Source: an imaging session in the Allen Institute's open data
# A motor cortex neuron that calls the spout back as it leaves

A mouse had to bring a water spout to its mouth using one neuron in its motor cortex. It succeeded on its first 79 trials and then got worse, winning only 24 of the last 51. Yet the neuron's most useful act did not change. About a tenth of a second after the spout was pulled away, before the tone that announced the trial, the cell fired a burst that started the spout back again. Relative to the cell's brightness, that burst was as strong late in the session as early, provided the mouse had just been rewarded.

What changed was the brightness. It faded against a fixed threshold until rest alone no longer earned water. This accident exposed how much the circuit's responses depend on recent events. After a reward, the neuron answers the departing spout, and one success tends to lead to the next. After a miss its burst is weak, and as misses accumulate a neighbour answers the start of the trial more and more strongly.

## The circuit and the task

The cells lay 125 µm deep in primary motor cortex, at the top of layer 2/3. This layer is generally understood to combine sensory and thalamic input and to pass the result to the deeper neurons that project out of the cortex. The mouse, a female of nearly five months, made the red calcium indicator jRGECO1a under the Thy1 promoter, which labels cortical pyramidal cells (Dana and colleagues, PLoS One, 2018), and I take the signals to be theirs. It also carried a genetic handle on noradrenaline neurons, but nothing in these signals can be assigned to that system.

Nineteen hand-picked cells were followed for 47 minutes at 19 frames per second. Three are small enough to be dendrites or other processes. One cell, the conditioned neuron, drove the spout; I call the other 18 its neighbours. Activity is given as a percentage of each cell's resting fluorescence at the time.

Each trial began with the spout withdrawing, followed 0.18 s later by a go tone. Whenever the conditioned neuron's fluorescence exceeded a threshold, the spout stepped forward, faster for a brighter signal. About nine steps within 10 s brought it in, and a lick then released water. After a reward, the next trial waited until the mouse had had two seconds to drink and the neuron had been quiet for half a second, and began 1.3 s later. After a miss it began in 1.3 s regardless. The mouse won 188 of 251 completed trials.

Mice are known to learn such tasks, sometimes raising a target neuron's activity within 15 minutes (reviewed by Hira, Neurophotonics, 2024). This animal's training history is not recorded here. All measurements below come from this one session, and the mechanisms are proposals.

## The neuron faded, and the task became hard

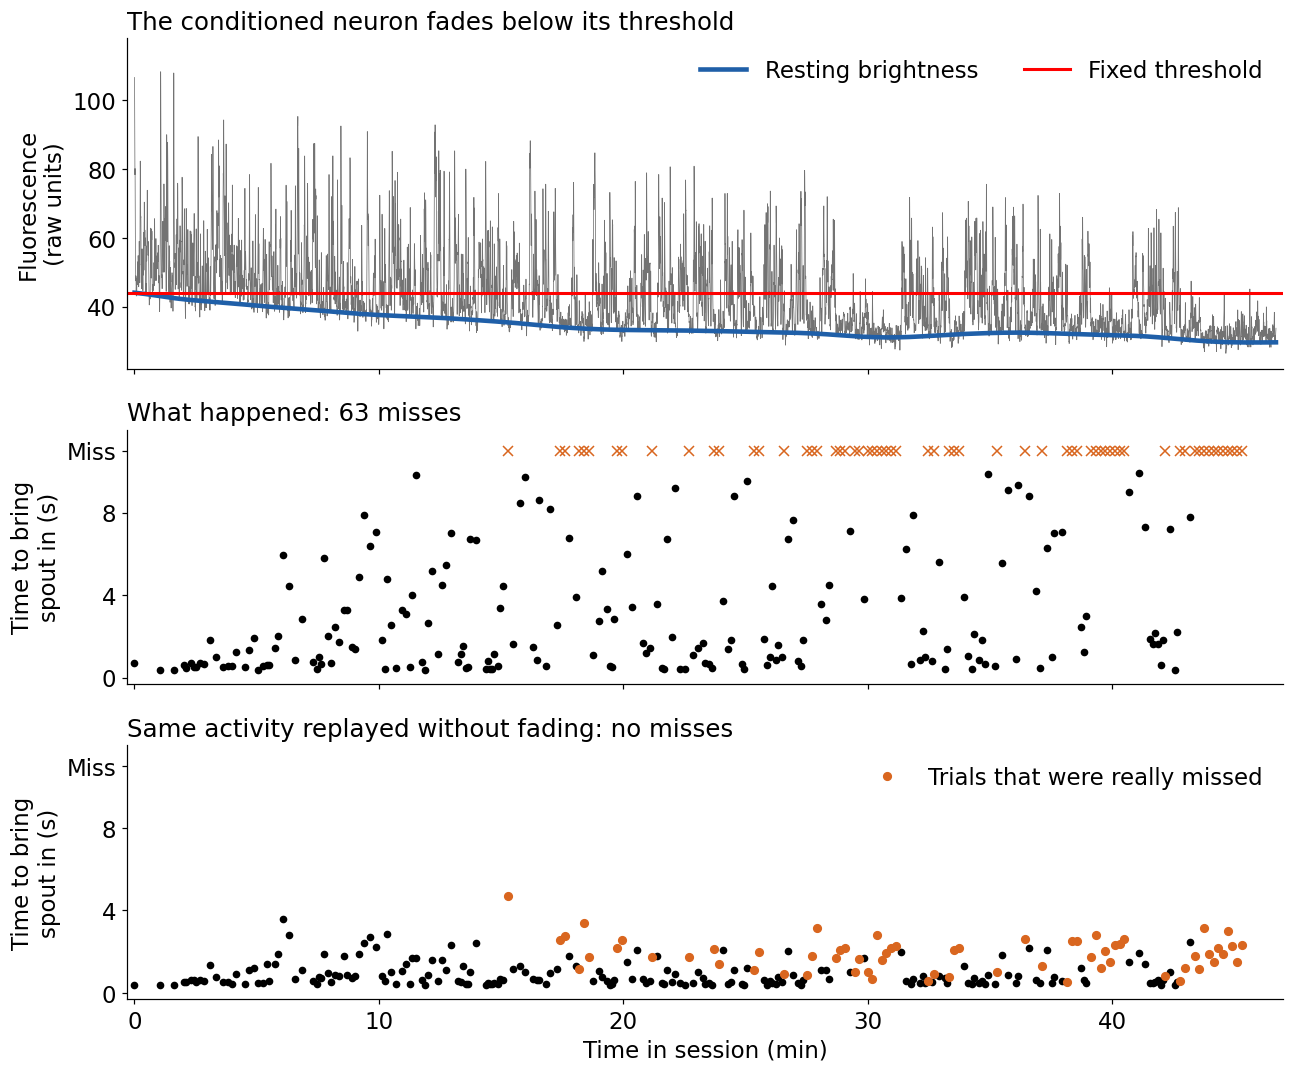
The conditioned neuron's resting fluorescence fell by 28% between the first and last five minutes. Every neighbour dimmed too, by 13 to 40%, and the median loss across the 19 cells was 24%. The threshold never moved. It lay 5% above the neuron's resting level in the first five minutes and 46% above it in the last five.

The neuron's trace, replayed through a model of the spout fitted to this session, reproduces the outcome of 247 of the 251 trials, with a delay of about 0.2 s from fluorescence to movement. When the same trace is restored to its initial brightness, all 63 misses become successes. Correcting only for the dimming seen in the neighbours still rescues 62.

This also deflates the perfect start. In the final minute, after the task had stopped, the neuron was almost idle. At the initial brightness even that trace would have brought the spout in within about two seconds, because ordinary measurement noise would have crossed the threshold. It would still have won at the brightness of minute 15, when the first miss came. The early run of success is therefore no evidence of skill, and the later decline is no evidence that skill was lost.

Bleaching of the indicator is the likely cause. The dimming was gradual and shared, while the focal plane wandered by only about 3 µm and returned to near where it began.

## The neuron answers the departing spout

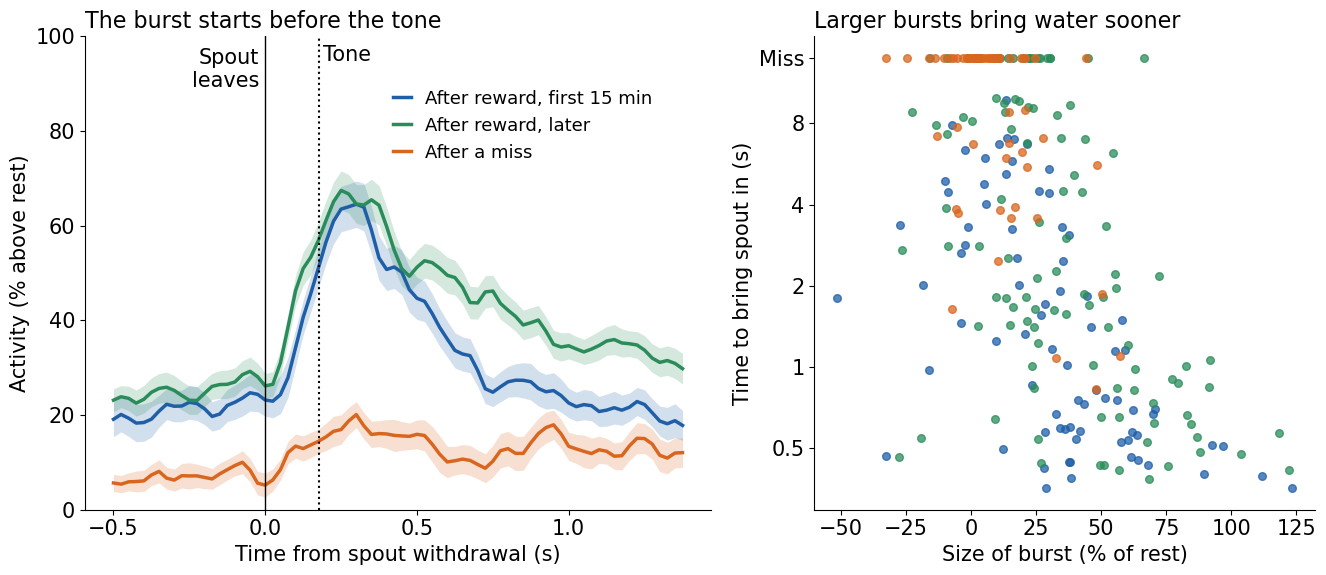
On trials that followed a reward, the conditioned neuron began to brighten about 0.1 s after the spout started to withdraw, and it peaked near 0.3 s. More than half of the rise was complete when the tone was due. Averaged over half a second, the burst added 33% of resting fluorescence. The bands in the figure are standard errors, and each dot is a trial.

These trials could begin only after the neuron had gone quiet, so the burst might have been a simple rebound. It was not: after 461 comparable pauses that were not followed by a withdrawal, the rise at the same delay was 3%. Nor did the whole field flash. Six neighbours rose at withdrawal, three fell and nine did not change reliably.

The burst largely set the pace of the trial. Larger bursts brought the spout in sooner (rank correlation −0.61), as they must for a cell wired to the spout. More telling is a replay in which the burst is replaced by the activity just before it. Among trials following a reward, the share won within one second drops from 36% to 9%.

The burst probably bought successes as well as speed. In that replay the share won at all slips only from 87% to 84%, but two-thirds of those wins come after the real water and can borrow the activity it evoked. With that activity swapped for stretches of waiting from nearby trials, success falls to 73%. The swap draws on slow trials and may overstate the loss, but real trials point the same way. Once misses had begun, the largest third of bursts after a reward led to success 94% of the time, and the smallest third 64%.

The burst did not grow with practice. It measured 32% before the first miss and 34% on later trials that followed a reward.

So short a latency suggests a sensory trigger, such as the spout moving past the whiskers or the sound of its motor, or else a rapid facial movement in reply. Somatosensory cortex and thalamus are plausible sources of that input. Whether earlier training built the response, or the experimenter happened to choose a cell that had it, cannot be told from one day.

## Success and failure come in streaks

Once misses had begun, the mouse won 79% of trials that followed a reward but only 37% of those that followed a miss. Outcomes clustered more than the gradual decline can explain (p < 0.001 against shuffles within stretches of the session).

The burst followed the same pattern. It measured 34% after a reward and 9% after a miss, and in the first second of the trial the spout advanced 5.3 steps in the one case and 1.3 in the other. The burst is not a brief afterglow of drinking, since it was equally large whether the water had come four seconds or more than nine seconds earlier. At 12 to 25 s it was 25% after a success and 12% after a miss, an uncertain difference.

One explanation is mechanical. After a success the spout retreats the whole way from the mouth, whereas after a miss it retreats only from wherever it had stalled. Success may therefore supply the stronger stimulus, which evokes the burst, which favours the next success. The neuron and the apparatus would then form a positive feedback loop. Recovery was quick: after the 23 rewards that ended a run of misses, the next burst was already 24%, and the mouse won 19 of those trials.

Distance alone is not enough, however. After misses, the burst did not reliably scale with how far the spout had travelled. Even after 15 near misses, with the spout most of the way in, it reached only 15%. The full response may need a spout right at the mouth, or a mouse that is engaged. Reward, spout position and engagement change together in this task, so their shares cannot be separated cleanly.

## During lapses, a different cell answers

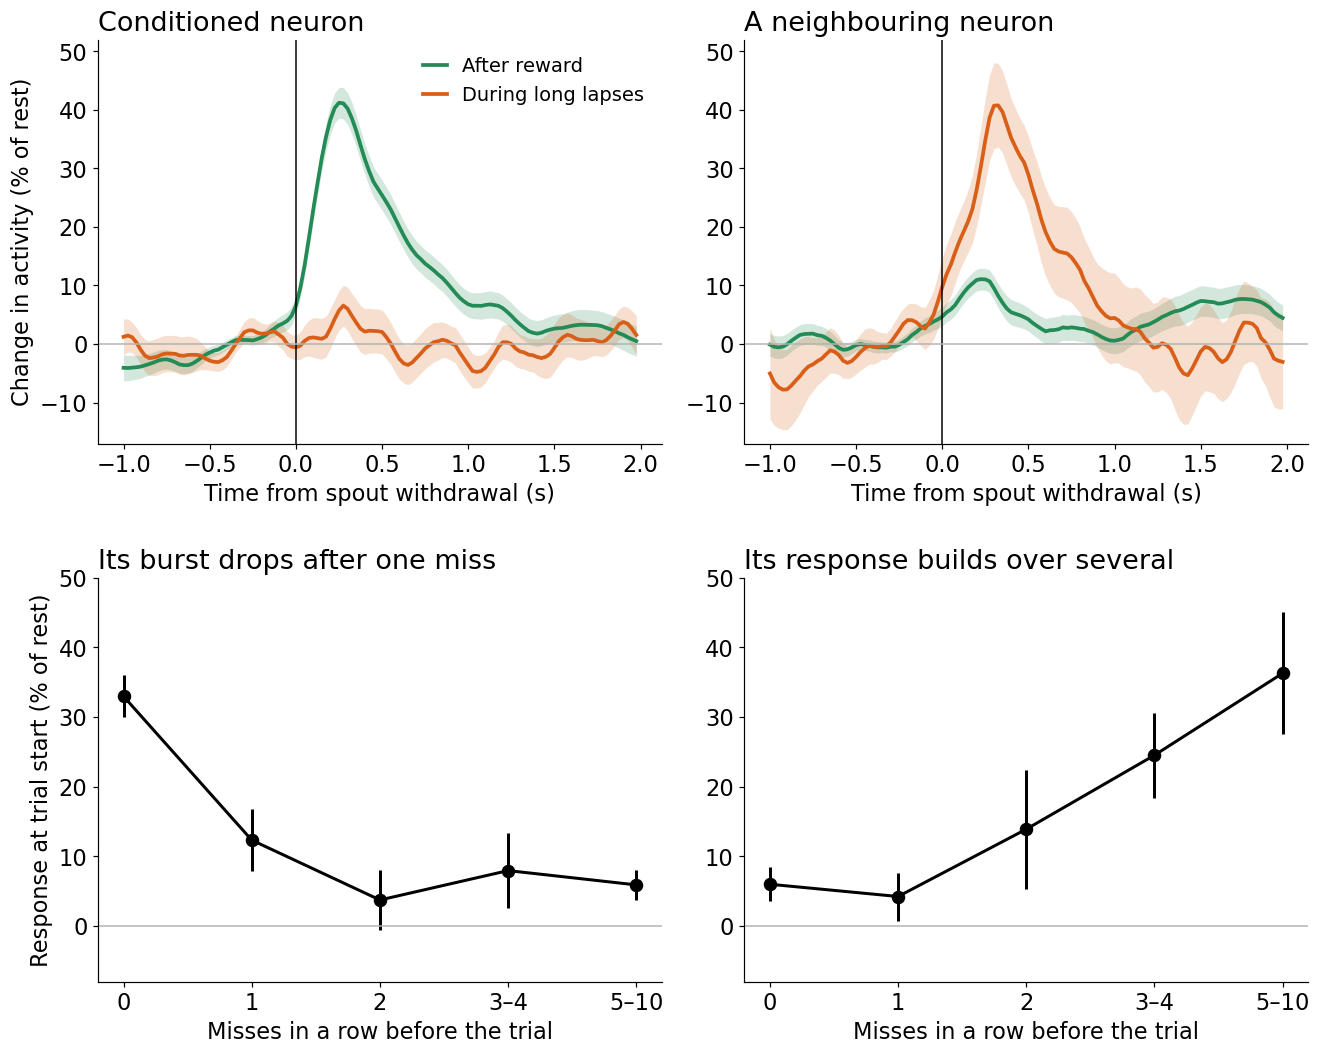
In the last third of the session the mouse had three long lapses, of 7, 8 and 11 consecutive misses, lasting 81 to 127 s; the last ran until the task ended. The conditioned neuron's calcium transients fell from about 12 per minute in the surrounding periods to fewer than 2. Much of that drop is the absence of rewards: counting only time spent waiting for the spout, the fall was from about 4.5 to 1.3. Its burst at the start of the trial shrank to 3%, indistinguishable from nothing. These measures are scaled to the cell's current brightness, and the loss held when the brain's position under the microscope was matched. Some loss is inevitable, though, since this cell's silence is what makes a miss.

The circuit as a whole did not shut down. The neighbours' transients slipped only from about 4 to 3 per minute. One neighbour even did the opposite of the conditioned neuron. Its response to the start of a trial was 7% after rewards (13% in the last third of the session) and 31% during lapses, and it was large in each of the three (25%, 42% and 27%). I found this cell by searching all 18, but the difference survives correction for that search.

The two cells did not simply trade places. The conditioned neuron lost most of its burst after a single miss. The neighbour's response built up slowly, from 4% after one miss to 14% after two and 36% after five or more.

The start of the trial therefore still reached motor cortex during a lapse, and the slow build-up suggests a drifting internal state. One guess is that the neighbour signals the alerting of a resting animal. Satiety, drowsiness or discouragement could each produce such a state. Pupil and body movements were not available to distinguish them, and the spout was mostly too far away to register attempts to lick.

## Each drink sets off an ordered sequence

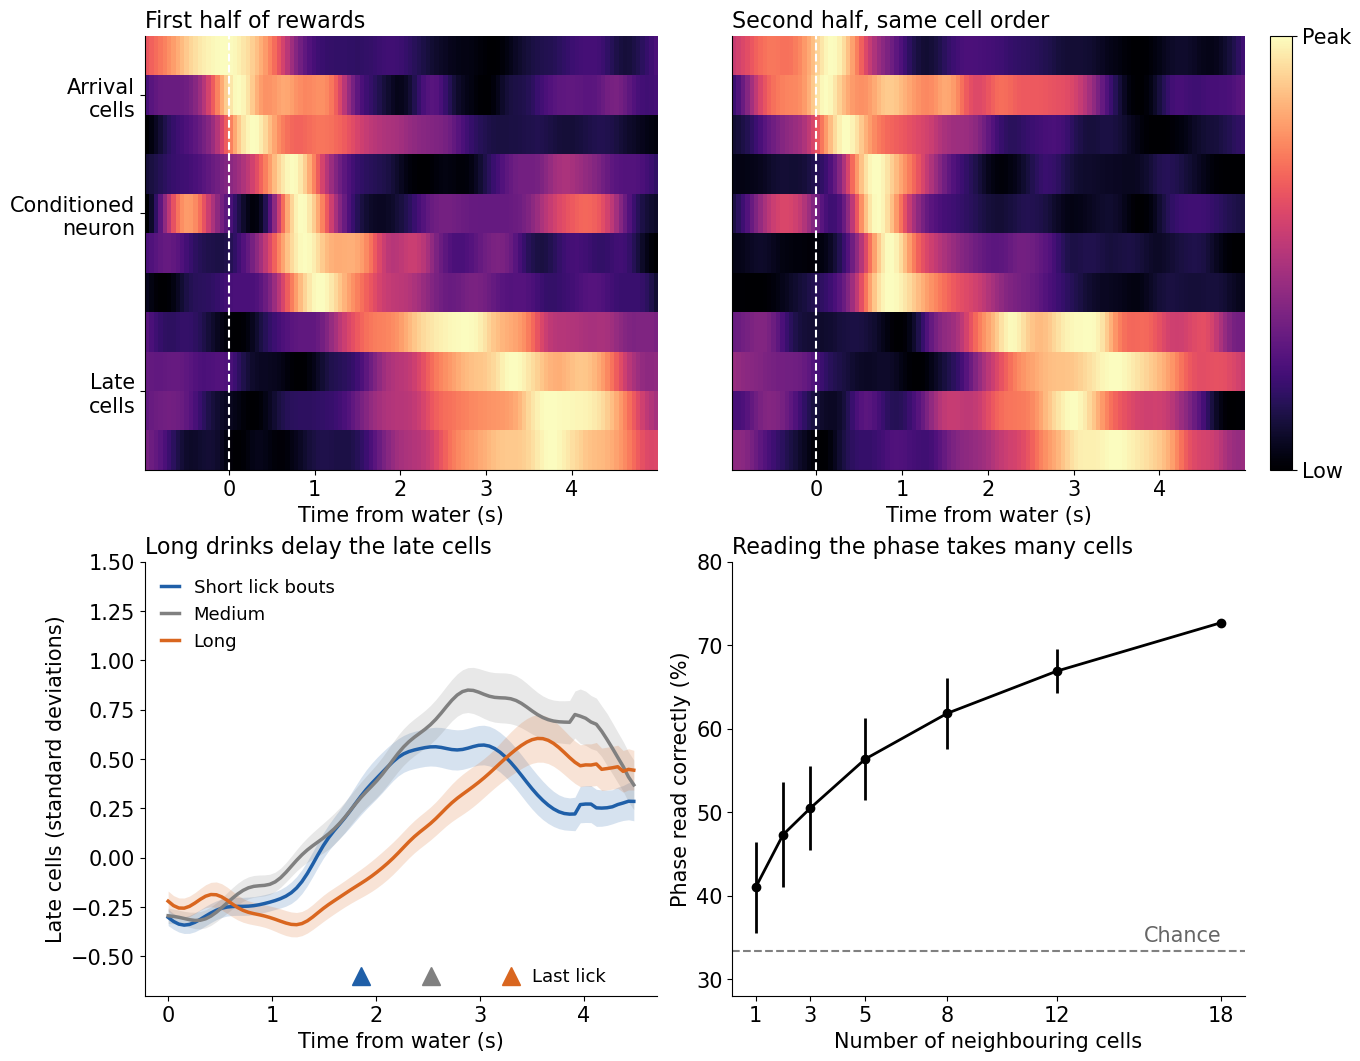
Seventeen of the 19 cells changed their activity around reward more than expected from randomly shifted reward times. Eleven did so strongly, and they fall into three groups.

Three arrival cells began to rise before the water, as the spout came in and licking started, and peaked 0.1 to 0.3 s after delivery. Four drinking cells, including the conditioned neuron and the neighbour that answered during lapses, peaked in a narrow window at 0.7 to 0.9 s. Four late cells were at their quietest around delivery and early drinking, and peaked at 2.9 to 3.7 s.

The first two groups seem to differ in what they need. On 14 occasions the mouse licked at an approaching spout and got nothing. The arrival cells were not reliably less active then than in rewarded bouts. The conditioned neuron's three partners in the drinking group all rose less, two of them reliably: the most responsive rose by 36% with water and 11% without. Dry bouts contained only half as many licks, however, so these cells could follow vigorous licking or swallowing as well as the water itself.

The late cells are tied to the winding down of the drink. When licking lasted about 3.3 s, they reached half height at 2.5 s. When it lasted 1.9 or 2.5 s, they did so at 1.6 s. They thus rose before the last lick and were delayed by long bouts, though the equal timing for short and medium bouts shows that the coupling is loose. The spout's withdrawal then cut them off. Their activity fell about three times as far as it did at the same time after water on trials where the spout stayed.

The sequence probably reflects successive actions of the mouth and face: reaching with the tongue, taking in water, and finishing. Each action would supply its own input, so no chain of connections among these cells is required. Cerebellar Purkinje cells are known to ramp up or down before a lick bout ends (eLife, 2022, 11:e71464), and the cerebellum reaches motor cortex through the thalamus. That route is a candidate for the late signal, though only a guess.

## Most of the neuron's output comes after it has won

On the average successful trial the conditioned neuron has two peaks. The first moves the spout. The cell then dips as the water arrives and fires again with the drinking group, peaking 0.8 s after delivery.

Of all its signal above threshold, 84% fell between a reward and the next trial, a period that filled 51% of the session. Only 12% fell in the 43% of the time when it could move the spout. The rules exaggerate this contrast, since success ends the useful period and continued activity prolongs the wait. But the later activity had a real cost, because the next trial could not start until it stopped. The median wait after water was 6.2 s, against a possible 3.9 s.

The rise from the dip to the second peak went from 19% before the first miss to 32% afterwards, with no change in the number of licks. Much of this reflects slower trials. After wins within a second, with the opening burst still decaying, the rise was 3%; after trials longer than 3 s it was about 40%, early and late alike. Two other drinking cells also grew, roughly twofold and threefold, whereas neighbours active after reward weakened in an earlier conditioning study (Hira and colleagues, Nature Communications, 2014, as described in the review above). It need not be plasticity, though. Once trial length, reward spacing and preceding activity were allowed for, no reliable trend over trials remained.

The conditioned neuron thus behaves like a drinking cell that has been given an extra job. Any strategy that made it more excitable overall would probably also lengthen the wait between trials.

## The pattern is stable, but no single cell carries it

While success fell by half, the 11 strongly modulated cells kept their places in the sequence. Their order in the first and second halves of the rewards agreed closely (rank correlation 0.95), and the median peak moved by 0.15 s. Much of that agreement reflects stable membership of the three groups. Peak times in the weakly modulated cells were not dependable.

From moment to moment the cells were weakly correlated, 0.07 on average and at most about 0.4, with no sign that any cell was recorded twice. I asked how well 0.8 s of activity could identify one of three phases on held-out trials: just before water, drinking, or just after the last lick. Chance is 33%. One randomly chosen neighbour gave 41%, five gave 56% and all 18 gave 73%, partly because measurement noise averages out. The best single cell, a late one, reached 55%. A readout trained on one half of the session scored 73% on the other, so the pattern outlasted the fading.

Brain movement is a serious rival, because licking shifts the tissue. The shifts, sampled once a second, were mostly under a micrometre, yet they alone identified the phase 62% of the time. They explained at most 6% of any cell's variance, however, and the 11 response profiles kept their shapes when their effect was removed. The neighbours still scored 62% after losing everything that the measured movement could predict, a step that also removes real lick-related activity. Glow from surrounding tissue is an unlikely source too, since the average of all the neighbours scored only 44%. The information lies in which cells are active.

## What this session suggests

This patch of layer 2/3 kept a steady description of the spout leaving, the spout arriving, the drink and its end. The interface drew on one piece of that description, a fast response to the spout's departure, and turned it into quick rewards. When fading made the task harder, the neuron did not enlarge that response. Performance came to depend on whether the response appeared, which it did mainly when the previous trial had been won.

One experiment would test this account: withdraw the spout from the mouth at unexpected times, without a tone and with or without a preceding drink. A sensory response should follow the spout wherever it falls in the trial, and a response gated by engagement should still fail during lapses.

